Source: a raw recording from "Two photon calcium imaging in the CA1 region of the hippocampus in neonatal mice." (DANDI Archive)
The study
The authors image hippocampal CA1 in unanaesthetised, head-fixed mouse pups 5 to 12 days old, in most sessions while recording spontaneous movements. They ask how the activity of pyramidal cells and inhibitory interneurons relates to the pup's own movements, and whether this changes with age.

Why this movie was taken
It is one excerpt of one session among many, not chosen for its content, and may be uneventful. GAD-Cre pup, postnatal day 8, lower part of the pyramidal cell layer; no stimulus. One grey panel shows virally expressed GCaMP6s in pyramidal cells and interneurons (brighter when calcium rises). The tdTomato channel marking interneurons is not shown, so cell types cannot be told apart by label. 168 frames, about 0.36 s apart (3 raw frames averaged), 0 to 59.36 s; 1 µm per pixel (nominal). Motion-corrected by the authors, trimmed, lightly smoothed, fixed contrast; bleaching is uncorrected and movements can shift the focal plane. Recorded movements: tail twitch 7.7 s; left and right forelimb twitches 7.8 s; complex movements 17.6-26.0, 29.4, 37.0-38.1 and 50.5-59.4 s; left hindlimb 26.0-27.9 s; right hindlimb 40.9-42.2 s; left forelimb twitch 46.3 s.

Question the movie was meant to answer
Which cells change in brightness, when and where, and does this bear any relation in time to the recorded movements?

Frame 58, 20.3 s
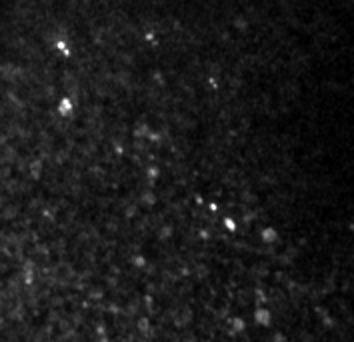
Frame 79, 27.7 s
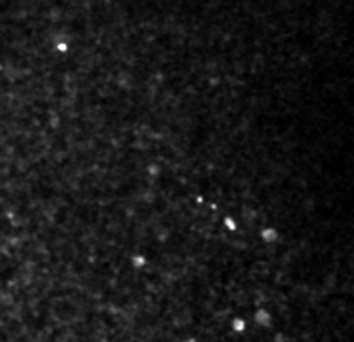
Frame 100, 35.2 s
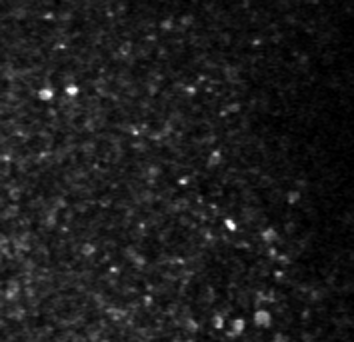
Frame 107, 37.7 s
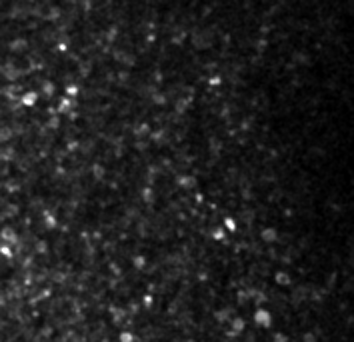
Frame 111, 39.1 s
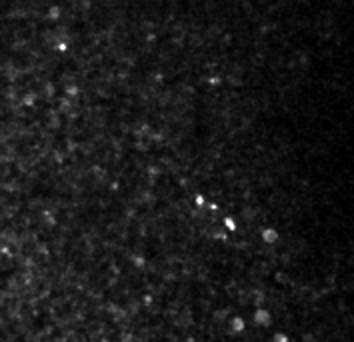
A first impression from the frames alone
A lower-right group is brightest when the left-side population is quiet. Frames: the soma beyond the persistent spot is bright at 25 to 27 s, climbs to a maximum near 40.5 s and is bright again at 50.8 s. These times sit close to the population minima at 28.1, 40.5 and 50.1 s. It is dim during the broad activity at 14.6 to 17.1 s and at 46.2 to 47.3 s. The lower-edge soma is bright at 25 to 28 s, 32 to 34 s and 48.7 to 49.1 s, and the spots above the persistent one are clear at 38.7 to 40.5 s and 48.7 to 49.1 s. The soma ramps over seconds and looks filled, not ringed. So the 'field-wide quiet' of the notes is not quiet here. Inference: these could be cells, perhaps interneurons, with a different drive that fire between population waves or help keep the others silent. They could also be slow, highly expressing cells, or lie in a part of the plane with different depth.

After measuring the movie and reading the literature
A few slow cells brighten between activity waves
In one minute of recording from the hippocampus of an 8-day-old mouse, four bright spots, at least two of them cell bodies, tended to glow for seconds while most cells around them were quiet, though not in every quiet period.

Most CA1 cells in this P8 clip fire in waves lasting a few seconds, separated by near silence. The first reader saw that some cells do the reverse. Two limits come first: the cells cannot be typed without tdTomato, and the clip holds only five deep quiet periods.

Within those limits the pattern is there for a few cells. The filled soma S1 is bright in 4 of 5 deep quiets and the lower-edge soma S2 in 3 of 5, although a spot with no correlation also scores 3. Correlations with activity carry more weight: S1 -0.52, S2 -0.44, unchanged in raw signal. Over the whole clip S1 is the most negative of 482 spots, beyond every time-shift. After 17.5 s other, unchecked spots are more negative.

The claim needs narrowing. In the quiet at 12.1 s, before the first complex movement, S1, S2 and one nearby spot are dark. After 50.5 s the two spots are active with the field. The cells form no territory: neighbours do not join and similar spots lie elsewhere.

Focus drift is unlikely: between 12.1 and 40.2 s the texture, the persistent spot and a filled soma are unchanged, while S1 rises by more than half. Averaging three raw frames could not produce rises lasting seconds; excerpting could produce a chance alignment.

The best reading is real activity of slow cells between waves, in a state opened by movement. Late recruitment by the waves is possible but not established. In 17.5-50.5 s the rise of S1 follows activity by 2.8 s (p 0.025), and the two spots pass the same test, but S2 fails. Over the whole clip only one of the four passes. S1 gains clearly after 4 of 8 waves, and its near-constant delay is not beyond chance. Movement explains part of the signals, mainly in the spots, but the negative link remains after its removal.

One of five other movies, a second P8 GAD-Cre pup, holds a suggestive cell that jumps after both large waves (p 0.16). The other four give no clear case.

That these are interneurons, or that they silence others, is untested. The source paper says pooled interneuron/pyramidal coupling at P5-8 is symmetric about zero. The nearest opened paper of the kind is on adult quiet-preferring VIP long-range cells. What is left as new is a few unidentified neonatal cells. The full 12,500-frame session with tdTomato would decide it.

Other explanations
1. Movement-opened state or delayed movement response, no special link to waves (about 25%). For: all but P213 are near-silent until 17.6 s; correlation with a decaying movement trace 0.60-0.74 (P199, P213), 0.37-0.45 (S1), 0.20-0.39 (S2). Against: partial correlations with activity stay negative (S1 about -0.5; P199 -0.28 to -0.36); in the second pup the jump at 31 s has no recorded movement.
2. Chance alignment of slow traces, four to five cycles (about 12%). For: one suggestive case in 5 other movies; lag tests mostly fail over the whole clip. Against: checks.
3. Focus drift (about 3%). Against: between 12.1 and 40.2 s the lower-right texture correlates 0.90, the filled soma (590, 598) and persistent spot (1100, 1086) are unchanged, yet S1 goes 495 to 772; shifts at most 1 px; different left cells light in most waves.
4. Slow, strongly expressing cells. Indicator decay can prolong the tails but not produce rises during quiet; cell health cannot be judged.

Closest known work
PMC9363116 (opened): same dataset and age; pooled E-I coupling at P5-8 symmetric about zero. Differs: no single anti-phase cells in the passages read.
PMC6261953 (opened): nearest of kind. Adult CA1 VIP long-range cells are more active in quiet wakefulness than in running. Differs: adult, identified, defined by behaviour and theta rather than local population waves.
PMC11554531 (opened; review citing Dudok et al. 2021, PMC7979482, which was not available): adult CCK basket cells silent in locomotion, active at rest, suppressing pyramidal and PV cells. Differs: adult, identified.
PMC9762703 (opened): neonatal CA1 network bursts and population coupling; no anti-coupled cells in the passages read.
PMC7486410 (opened): early-born GABA hub cells, recruited with synchronous events in adult in vivo recordings; opposite sign.
Left as new: only that a few unidentified P8 CA1 cells show this pattern.

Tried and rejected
Focus drift, background subtraction for S1 and S2, and frame shifts. Near-identical consecutive frames were looked for and none found. Template similarity as a focus index was dropped because activity itself lowers it (r -0.81); the persistent spot's width was not used. A lower-right territory was rejected. A fixed 4 s wave-to-peak delay was rejected as beyond-chance evidence (p 0.32). A general link of long duration with anti-phase (r -0.32 to -0.41 here) is not seen in the other five movies (-0.17 to +0.12). Searches for identified neonatal anti-phase interneurons found none.

